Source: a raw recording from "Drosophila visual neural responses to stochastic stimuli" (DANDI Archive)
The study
The authors altered ion channel expression in single cell types of the fly motion-detection circuit, to ask how the timing of excitatory and inhibitory inputs relates to the speed tuning of the direction-selective T4 and T5 cells. Tm3 is an excitatory medulla input to T4.

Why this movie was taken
It is one of many recordings of neural activity during visual stimulation, in control and manipulated flies; it was not picked for what it shows and may be uneventful. A living female Drosophila with RNAi against the potassium channel slowpoke in Tm3 was imaged by two-photon microscopy (930 nm) in the optic lobe. Tm3 axons carry GCaMP6f, brighter when calcium rises. Single fluorescence panel, grey scale, 195 frames over 0 to 59.69 s, about 0.31 s apart; each averages 4 raw frames (1449-2228 of 11577), so faster changes are blurred. Times assume 13 Hz; the series header says 3 Hz, taken to be an error. Stored frames appear already motion-corrected, which can leave black margins and jumps; bleaching is uncorrected. 1 px smoothing, fixed contrast, enlarged 2x. The stimulus during the clip and the scale are unknown; orientation may be rotated or mirrored. Horizontal stripes or uniform background flicker are probably stray stimulus light.

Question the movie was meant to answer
How does calcium in the axons of slowpoke-RNAi Tm3 neurons vary over time and across the field during a visual-stimulus session?

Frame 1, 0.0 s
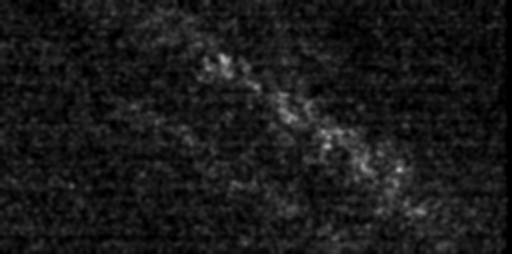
Tm3 neurons carry brightness-increment (ON) signals through the fly's medulla, and this recording samples calcium in their axons. In other work, L1 lamina neurons, driven by photoreceptors, release glutamate when light falls; light turns L1 down, Tm3 calcium rises, and acetylcholine is released onto T4 dendrites in layer M10. This sign change does not depend on one synapse: glutamate-gated chloride channels and GABA receptors both contribute, and single cell types downstream of L1 withstand losing the glutamate receptor [PMC6845231]. T4 compares this excitation with differently timed inputs to compute motion direction.

Slowpoke is a calcium-activated potassium (BK) channel that normally helps repolarise the membrane when depolarisation and calcium rise together. Knocking it down in Tm3 should alter the timing of Tm3's response, and so perhaps the speed to which T4 is tuned. A single clip without a control cannot show that effect.

At the start, the axons hold low but detectable GCaMP6f signal. The brightest arbors form a broken oblique band of clusters, as expected for terminals spread along one layer, probably M9/M10. Clusters should not be read as one cell per column, because Tm3 arbors there lie between the columns and match them only loosely [PMC5435463]. A fainter parallel band probably marks a second level of Tm3 arborisation, perhaps M5. Cluster brightness is uneven, which could reflect calcium, indicator expression or how much arbor lies in the focal plane. With photon noise this high and only one time point, ongoing activity cannot be separated from resting fluorescence.

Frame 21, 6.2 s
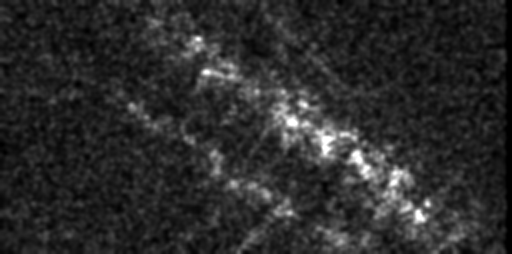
Tm3 terminals along the layer now raise calcium together, in two bouts, after first falling to a minimum. The main terminal band nearly fades into the noise at about 2-3 s, jumps at 4.0 s and peaks at 4.9 s, falls back by 5.5 s, then climbs to about four times its earlier low by 6.2 s. The second band follows the same bouts, and thin neurites emerge beside and between the layers. Clusters reappear in nearly the same places, which favours calcium entry into the same arbors over new structures drifting into focus, although a small focal shift could contribute.

Because the rise spans the whole band and both layers, a shared drive is likely, probably a wide-field brightness change that relieves Tm3 of L1's inhibition. Stray-light striping changes from fine to broad bands at 4.0 s, and the stray light then fluctuates: it is bright at 4.6 s, just before the first peak, dim around the 5.5 s dip, and bright again at 6.2 s. Tm3 is therefore probably following a flickering stimulus. GCaMP6f is fast enough for this, halving in about 0.3 s at 20 °C [PMC5138832]. Clusters brighten unequally, perhaps through local contrast, expression or focus. Slowpoke loss might enhance calcium entry, but this clip cannot test that.

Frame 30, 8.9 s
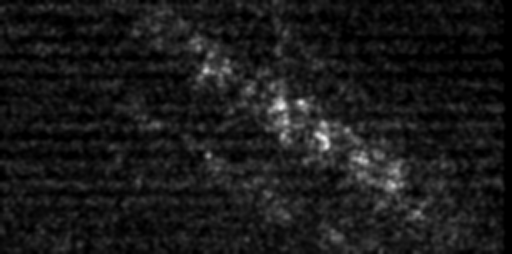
Tm3 terminals reach a peak and then lose the calcium they gained, in steps shared along the band and with one strong rebound. The main band peaks at 6.5 s, drops sharply at 7.1 s, regains about four-fifths of its rise by 7.7 s, falls again by 8.0 s, and at 8.9 s keeps about a third of it. The second band keeps a similar fraction, so its near disappearance mostly reflects its dimmer start and not faster calcium clearance. The surviving clusters keep their places, which favours falling calcium over loss of focus.

The rebound shows that drive was interrupted and renewed, so this is not one smooth decline. Stray light brightens strongly at 7.4 s, just before the 7.7 s rebound, as it did before the earlier peaks, which fits Tm3 following shared brightness changes. After 8.6 s the signal needs almost a second to halve, slower than GCaMP6f alone, so some calcium entry probably lingers. Fine stray-light stripes, present during the earlier low, return at 8.9 s, suggesting that the stimulus changed just then. Slowpoke loss could slow repolarisation, but without a control this decay cannot be attributed to it.

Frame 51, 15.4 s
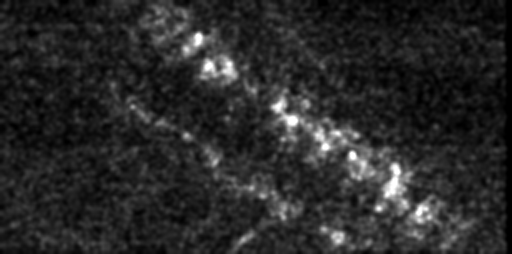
Tm3 terminals complete a second shared calcium cycle, falling to a low and then rebounding in two surges along the band and in both layers. Calcium drains unevenly: one central group of terminals stays bright at 9.8 s while others dim, and from 10.5 to 13.8 s nearly all sit close to the noise. At 14.2 s the main band more than triples within one 0.3 s step, falls back at 14.5-14.8 s, and by 15.4 s surges about half as high again, now including the clusters at its upper end, while the second layer and its thin neurites stand out.

Such quick swings suggest abruptly switched drive, probably a stimulus change that relieves L1's inhibition. Fine stray-light stripes fill the low and vanish with the 14.2 s jump, as in the first cycle, and the dip comes when stray light is very dim at 14.5 s. This strengthens the case for stimulus-locked activity over spontaneous activity, although the stimulus itself remains unknown. Most clusters return to their earlier sites, but some differ in shape, so a slight focal shift may add to the calcium change.

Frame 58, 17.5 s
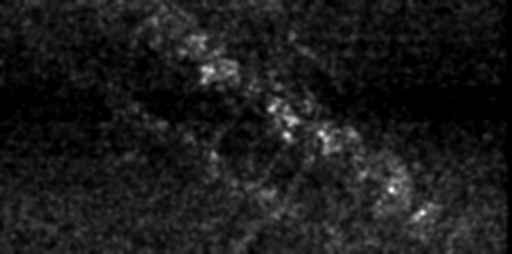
Tm3 terminals lose calcium again, at unequal rates along the layer and with a partial rebound on the way. Main-band clusters dim by 16.0 s; upper and central ones are bright again at 16.6 s, while those toward the lower end stay weaker, and by 17.5 s the band keeps about two-fifths of its rise. The second layer keeps about a third of its own rise, so the two levels lose calcium nearly in step. The lower end dims even though stray light raises its background, so the loss of signal there is not a background effect.

The decline takes about two seconds, longer than GCaMP6f decay alone, so calcium entry is probably waning or being repeatedly interrupted, through adaptation or a fluctuating stimulus. It proceeds under broad stray-light bands, with no fine stripes, so it may be a dip within the active phase. The rebound at 16.6 s coincides with brighter stray light, which favours a shared brightness change. A neurite entering the lower clusters appears and disappears between frames, however, so small focal shifts probably add to the unevenness.

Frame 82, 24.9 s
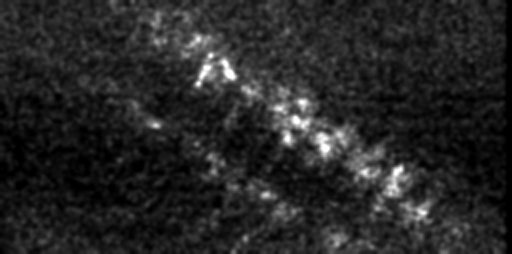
Tm3 terminals switch between two shared calcium states, with a third steep rise now complete. They first recover strongly at 18.8 s, so the decline to 17.5 s was a dip within the active phase. Calcium then collapses along the band and in both layers, halving in about 0.4 s and nearing the noise by 20.0 s. It stays there through 23.7 s, creeps up from 24.0 to 24.6 s, and more than doubles in one step to a high at 24.9 s.

Rises near 4, 14 and 24 s suggest a cycle of about 10 s. Fine stray-light stripes again span the low, which favours alternating stimulus and rest periods over spontaneous activity. This time calcium lags the end of the stripes by almost a second, and stray light is very dim at 24.3 s before it brightens at 24.6-24.9 s, so an active phase that opens dark probably gives Tm3 little to respond to. Tm3 responds transiently to brightness steps in other work [PMC12672718], so seconds of fluctuating high calcium probably reflect repeated brightenings, not one sustained step. Many clusters return to their former sites with comparable brightness, arguing against substantial bleaching or exhausted calcium entry; altered shapes among the upper arbors could reflect different local drive or slight focal movement.

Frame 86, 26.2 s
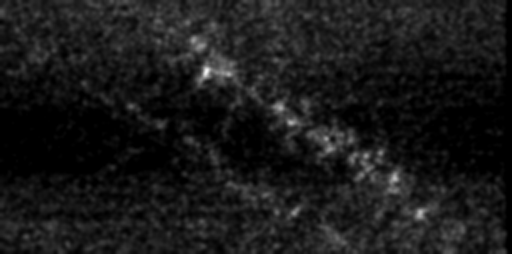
Tm3 terminals lose part of their calcium soon after the third rise, probably because the drive at stimulus onset is transient. Main-band calcium drops by 25.2 s and keeps falling step by step to 26.2 s, when about two-fifths of the rise remains, well above the earlier lows. The second layer keeps nearly the same fraction of its smaller rise, so the two levels decline together.

A dark stray-light band lowers the background behind the central columns at 26.2 s and exaggerates their dimming. However, terminals at the upper and lower ends also fade against a brighter background, so calcium probably falls there too.

Broad bands persist without the fine stripes that marked earlier lows, so this is more likely a dip within the active phase than its end. L1 inhibition returning as brightness falls, or adaptation, could cause it. Changing cluster shapes leave room for small focal shifts.

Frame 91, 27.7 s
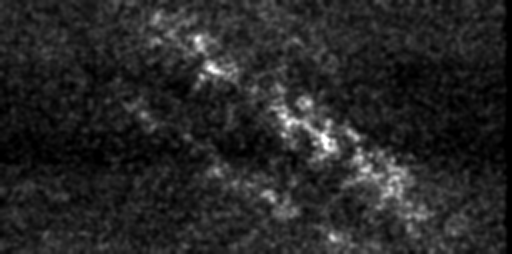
Tm3 terminals refill with calcium after a weak middle stretch, supporting the reading that the fall at 26.2 s was a dip within the active phase. Main-band calcium stays level to 26.8 s, slips to its lowest point of this phase at 27.1-27.4 s, then nearly doubles by 27.7 s, most strongly in central and lower clusters. The second layer nearly doubles too. The background behind the central clusters is no brighter than at rest, so it does not create their gain.

A jump within about 0.3 s fits GCaMP6f's rise time and suggests abruptly renewed drive. Stray light elsewhere in the frame brightens strongly in the same step, so a shared brightness increase that lowers L1's inhibition is the likeliest cause. Repeated surges like this one and that at 18.8 s favour a changing stimulus over one sustained step.

A neurite reaching the lower clusters stands out at 26.5-26.8 s but is lost by 27.4 s, before the terminals brighten. Slight focal movement therefore probably contributes to the changing cluster shapes.

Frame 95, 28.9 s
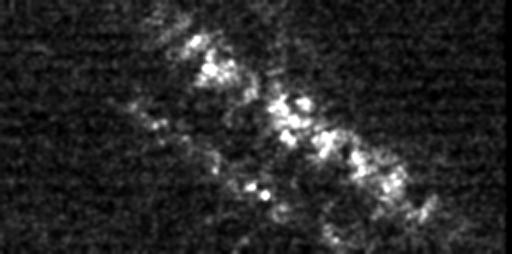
Tm3 terminals dip briefly, then surge to the highest calcium seen so far. Both layers weaken at 28.3 s, the whole main band is far brighter by 28.6 s, and at 28.9 s the upper and central clusters are brighter still. Two compact varicosities in the second layer also stand out.

Such a fast dip and rebound fits interrupted and renewed drive, with L1's inhibition probably lifting along the whole band. Stray light brightens at 28.6 s, as the surge starts, and fades slightly by the 28.9 s peak, so added background does not make the peak. Fine stray-light stripes return just as calcium peaks, so they do not by themselves indicate low calcium; they may mark a switch to the rest display. The strong recovery at 18.8 s also came late in its active phase, so a response to stimulus offset is possible for both surges. A last brightening within the stimulus explains this one more simply, because calcium was already high before the stripes returned. Cluster sites mostly persist, but changing shapes in the central arbors suggest slight focal movement adds to the swings.

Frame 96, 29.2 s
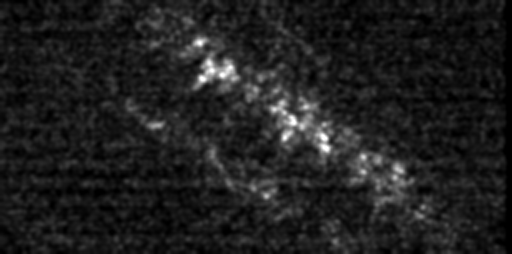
Tm3 terminals shed about half of their calcium within about 0.3 s of the surge, so that peak was a brief transient. Lower main-band clusters dim most and central ones less, while the upper group stays fairly bright. The two compact varicosities in the second layer also fade sharply. A fall this fast is close to what GCaMP6f decay allows [PMC5138832], which suggests drive stopped abruptly, probably as L1's inhibition returned, rather than waning as in the first cycle.

The timing, about 10 s after the collapse that followed the 18.8 s surge, and the fine stripes since 28.9 s fit the start of a third rest period. Calcium is still well above the earlier lows, though, so this could be another dip.

A thin neurite along the second layer looks sharper as the terminals around it dim, which could be loss of their glare or a slight focal shift. The process beyond the main band does not brighten, so there is no firm sign that movement causes the uneven loss.

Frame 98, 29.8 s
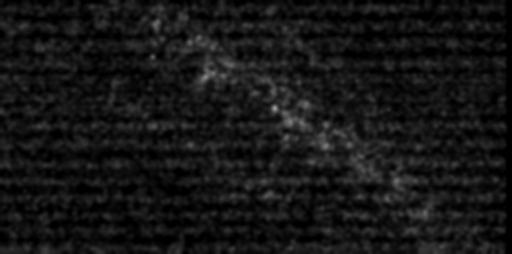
Tm3 terminals now lose most of their remaining calcium, so the fall at 29.2 s was the start of a collapse, not another dip. At 29.5 s only the upper and central main-band clusters stay clearly bright, and by 29.8 s these too have dwindled to a faint band. The second layer and its neurites sink nearly into the noise. Surviving clusters keep roughly their places, so falling calcium is a better explanation than wholesale loss of focus, although a small shift could add to it.

From the 28.9 s peak, the collapse takes under a second, near GCaMP6f's own decay. Calcium entry has probably almost stopped as L1's inhibition returned, leaving pumps and exchangers to clear the terminals. Fine stripes now cover the field, and the timing, about 10 s after the previous collapse, supports a third rest period. No long calcium tail is apparent, but without a control this says little about slowpoke's role.

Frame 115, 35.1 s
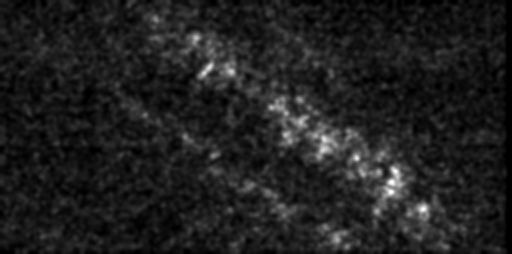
Tm3 terminals rest near baseline for about four seconds, then refill with calcium in a fourth shared rise. The main band settles to its floor by about 31.4 s and stays there through 33.5 s, while the second layer stays close to the noise. At 34.2 s calcium almost triples in one 0.3 s step, most strongly in the lower terminals, and by 35.1 s central clusters are brighter and the second layer shows distinct varicosities.

The rise falls where a cycle of about 10 s predicts, and fine stray-light stripes again span the low and vanish with it, strengthening the case for renewed visual drive that probably relieves L1's inhibition. The chain of lower terminals was already faintly visible in place at 31.7 s, so calcium entry explains its brightening better than refocusing. Unlike after the third rise, calcium is still high about a second later, so an early drop is not a fixed feature of each cycle; recent stimulus history may decide it.

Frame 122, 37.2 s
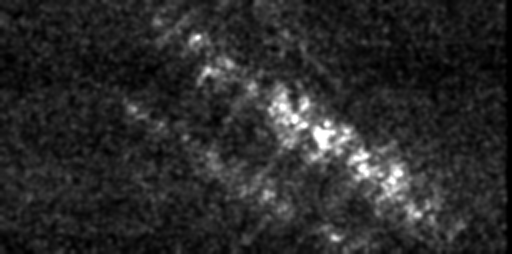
Tm3 terminals keep calcium high through this part of the fourth active phase, in two shared peaks with different leading clusters. The whole band climbs to a peak at 36.0 s, when upper, central and lower-end clusters are all bright, and the lower clusters weaken first at 36.3 s. After a broad dip at 36.6 s, central and lower terminals surge at 36.9 s, and the central clusters and their lower neighbours are brighter still at 37.2 s, while the upper group hardly follows.

Stray light brightens at 35.7 s and again, most strongly, at 36.9 s, each time one step before a calcium peak. That order favours a shared brightness change relieving L1's inhibition and is not what added background would produce. The unequal second peak exceeds photon noise, so local contrast or slight focal movement probably adds to the shared drive. The sequence is too irregular to call a travelling wave.

The second layer is clearest at 35.7-36.3 s and does not join the 36.9 s step, as the central main band surges, but it recovers by 37.2 s. Arbors at the two levels may therefore differ briefly in calcium.

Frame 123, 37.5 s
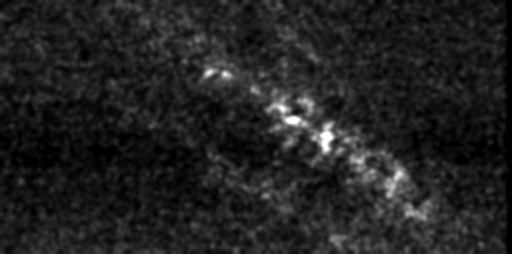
Tm3 terminals lose over a third of the calcium from the 37.2 s surge within about 0.3 s, but not equally. The uppermost cluster loses most and nearly fades, lower main-band clusters dim clearly, and a compact core in each of two central clusters stays bright; in the upper pair nearer the centre two spots remain. The second layer keeps about half of its rise, though the varicosities at its ends fade. A dark stray-light band exaggerates the loss beside the central columns, but the uppermost cluster fades where the background is brighter, so calcium falls there.

A drop this fast is near GCaMP6f's decay limit, so drive probably stopped abruptly in many terminals as brightness fell and L1's inhibition returned. Fine stripes are absent and the cycle predicts activity until about 39 s, so this could be another dip within the active phase or the start of an early decline. The bright central cores have changed shape, however, so a slight focal shift probably adds to the uneven loss.

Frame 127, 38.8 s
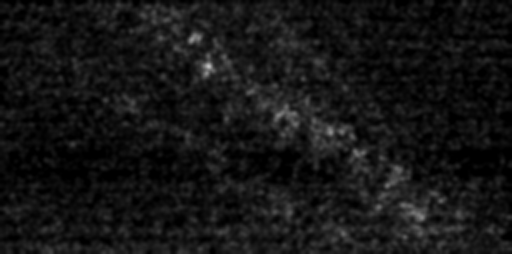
Tm3 terminals drain towards rest as the fourth active phase apparently ends. Central clusters dim first, at 37.8 s; some lower ones rebound briefly at 38.2 s, then nearly all weaken through 38.5 s and drop further by 38.8 s. The fall at 37.5 s therefore now looks more like the start of a stepwise decline than an isolated dip. Lower terminals lose signal at the last step even though the background around them rises slightly, so stray light does not explain that loss.

Calcium entry probably wanes as L1's inhibition returns at different times across columns, because the decline from 37.2 s is slower than the third collapse and outlasts GCaMP6f decay. Fine stray-light stripes return on the expected 10 s cycle, this time without a matching surge, which weakens the idea that stimulus offset itself excites Tm3. Two upper clusters stay comparatively bright, but one lies beyond the earlier upper pair, so slight focal movement may contribute.

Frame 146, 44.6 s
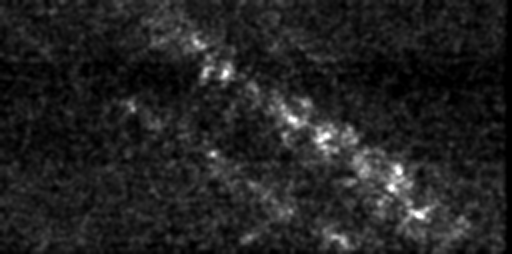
Tm3 terminals drain slowly through a fourth rest period, then refill abruptly in a fifth shared rise. Central and lower clusters gain slightly at 39.1 s, as fine stripes take over and stray light recovers from a dim spell. Central main-band clusters still hold calcium at 39.7-40.0 s, after the upper pair has faded, and nearly all sit near the noise from about 41 to 44.0 s. By 44.6 s both layers are bright along their length, including arbors at the lower end of the second layer.

Rises near 4, 14, 24, 34 and 44 s, with fine stray-light stripes again spanning the low and vanishing at 44.0 s, make visual drive more likely than an internal rhythm. Stray light is dim at 44.0 s and brightens as calcium climbs, so a shared brightening probably lifts L1's inhibition along the band. The strong refill argues against severe bleaching or exhausted calcium entry.

The slow fade outlasts GCaMP6f decay, unlike the collapse after 28.9 s. The small rebound at 39.1 s accounts for part of it; waning residual calcium entry or slow clearance could cause the rest, but slowpoke's role cannot be judged without a control.

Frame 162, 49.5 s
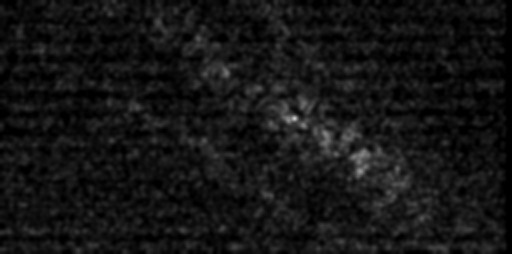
Tm3 terminals pass through a fifth active phase in two bouts, then drain towards rest. The calcium gained at 44.6 s slips along most of the band by 45.5 s, sparing a few compact spots, and is lowest at 46.2 s. Both layers and their neurites then surge from 46.5 s to a peak at 47.4 s, about twice that level, and are already falling by 48.0 s, although the upper and central main-band clusters remain bright.

Renewed brightening that lifts L1's inhibition probably drives the second bout. It precedes the fine stray-light stripes, which return at 48.9 s, so it is not a response to stimulus offset. The decline also begins before they return, with only a slight hold at 48.6 s, and no surge follows their return, when stray light dims.

By 49.5 s the central clusters and the one just below them retain faint calcium. Most of the fall comes in one step after 49.2 s, as fast as GCaMP6f decay allows, so this remnant need not mean slow clearance.

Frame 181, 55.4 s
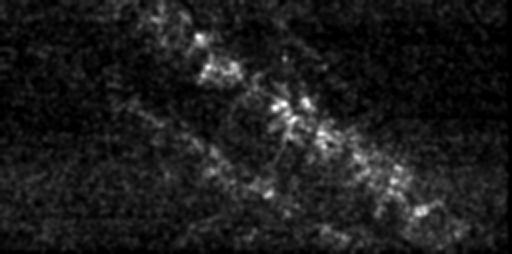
Tm3 terminals clear their remaining calcium, rest for about three and a half seconds, then refill haltingly in a sixth shared rise. The faint signal at 49.5 s has mostly gone by 50.5 s, and the main band stays just above the noise through 53.8 s. Calcium returns moderately at 54.2-54.5 s, mainly in one upper cluster and the lower terminals, and dips at 54.8 s. By 55.4 s nearly the whole band and the second layer are far brighter, although the background behind the upper and central clusters has darkened.

The sixth rise keeps the cycle of about 10 s, and fine stray-light stripes again span the low and vanish with it, so visual drive probably lifts L1's inhibition. The dip falls when stray light is at half its resting level, and the larger rise follows its recovery at 55.1 s, which suggests that Tm3 waits for a strong enough brightening. A thin process from a central cluster toward the second layer, visible at 55.4 s, is probably a Tm3 axon linking its two arbor levels, although slight refocusing may help reveal it. The strong refill shows no obvious cumulative bleaching or fatigue.

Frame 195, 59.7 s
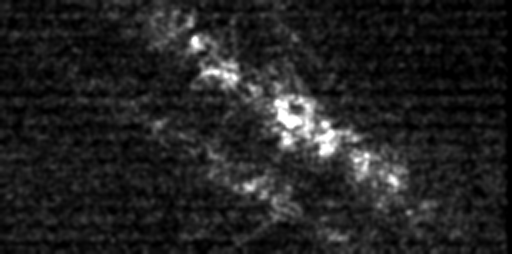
Tm3 terminals stay active through the sixth active phase, then surge in the central columns as it ends. Calcium rises in repeated pulses along both layers, near 56.0 and 56.9 s, to a shared peak at 57.8 s, then loses over 40 percent by 58.5 s. Fine stray-light stripes are back by 59.1 s, yet calcium climbs again: the central clusters more than double by 59.4 s and are still intensely bright at 59.7 s, joined by the uppermost cluster, while the lower end of the main band dims.

Stray light is very dim at 58.5-58.8 s and recovers when the stripes return, so the switch to the rest display was probably itself a brightening. An ordinary ON response, in which L1's inhibition lifts, would explain this late surge without a special response to stimulus offset. It also fits 48.9 s, when stray light dimmed at the switch and no surge followed.

The central terminals surround a dark core. The core keeps its place through the active phases, so it is probably real anatomy and not a calcium pattern of this frame. In other work, Tm3 arbors at this level lie around columns occupied by Mi1 [PMC5435463], so unlabelled column processes may fill it. Slight focal movement may add to the unequal cluster changes.

The clip ends before any collapse, but such strong late calcium argues against severe bleaching. Without a control, slowpoke's effect remains untested.

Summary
Tm3 neurons relay brightness increases to T4. In other work, light reduces L1's glutamate release, which with GABA-dependent inhibition gives Tm3 its ON response [PMC6845231]. Here Tm3 arbors form a strong main band, probably M9/M10, and a fainter second layer. They alternated between shared low and high calcium about every 10 s. Calcium rose near 4, 14, 24, 34, 44 and 54 s and sank close to baseline at about 2-3, 11-13, 20-24, 30-33, 40-44 and 50-54 s. Fine stray-light stripes spanned the lows and vanished at or just before the rises, so visual drive is likelier than an internal rhythm. Within active phases calcium pulsed (for example peaks at 4.9, 6.5, 7.7, 15.4, 28.9, 36.0, 37.2, 47.4 and 57.8 s). It tended to rise about 0.3 s after stray light brightened and to fall after it dimmed, as expected if Tm3 follows a shared flickering stimulus with transient ON responses. The same relation appears in clips from two other slowpoke-RNAi flies. Calcium halved in about 0.3-0.4 s after 18.8 and 28.9 s, near GCaMP6f's own decay, but more slowly after 8.6 and 37.2 s. Mean calcium in the sixth active phase was about as high as in the first, arguing against severe bleaching or fatigue.

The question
The movie answers this partly. Over time, calcium in slowpoke-RNAi Tm3 axons follows a shared cycle of about 10 s, with roughly 5 s active and 5 s at rest, seen in low frames such as 22.2 and 43.7 s against the high frame at 24.9 s. Across the field, both layers rise and fall nearly in step, and most of the variation is common to all clusters. Smaller differences exceed photon noise: at 29.2 s upper and central terminals outlast others, and at 59.7 s central ones dominate while the lower end is weak. Expression, local contrast and small focal shifts could each cause these differences. A control clip shows the same alternation of stripes, so the cycle is probably the stimulus schedule and not a product of the knockdown. That clip comes from another part of the session and responds in fewer phases, so it cannot serve as a matched control. The stimulus is known only through stray light, averaging hides fast kinetics, and slowpoke's effect cannot be judged.

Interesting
1. Tm3 calcium sometimes surges as fine stripes return (18.8, 28.9, 59.1-59.7 s), but barely at 39.1 s and not at 8.9 or 48.9 s. Stray light brightened at or just before the surges and dimmed at the two switches without one. A plain ON response to the last brightness step is therefore likelier than a special offset response. Confidence is moderate. Aligning calcium to the stimulus log, and ending stimuli on controlled bright or dark levels, would decide.

2. Central terminals keep calcium into some rests (9.8, 39.7-40.0 s), longer than GCaMP6f decay predicts, yet other collapses are fast. A late weak brightening, residual calcium entry or slow clearance could cause this. Confidence is moderate for the slow fade, low for its cause. Faster imaging after brief and long stimuli, in RNAi and control flies, would test both history and slowpoke.

3. Central terminals surround a dark core, vivid at 59.7 s but present in nearly all active frames. Tm3 arbors lie between Mi1-defined columns in other work [PMC5435463], so the core may be a column filled by unlabelled processes. Confidence is high that the core persists, low for what fills it. A membrane marker imaged in a z-stack, with Mi1 or T4 dendrites co-labelled, would decide.

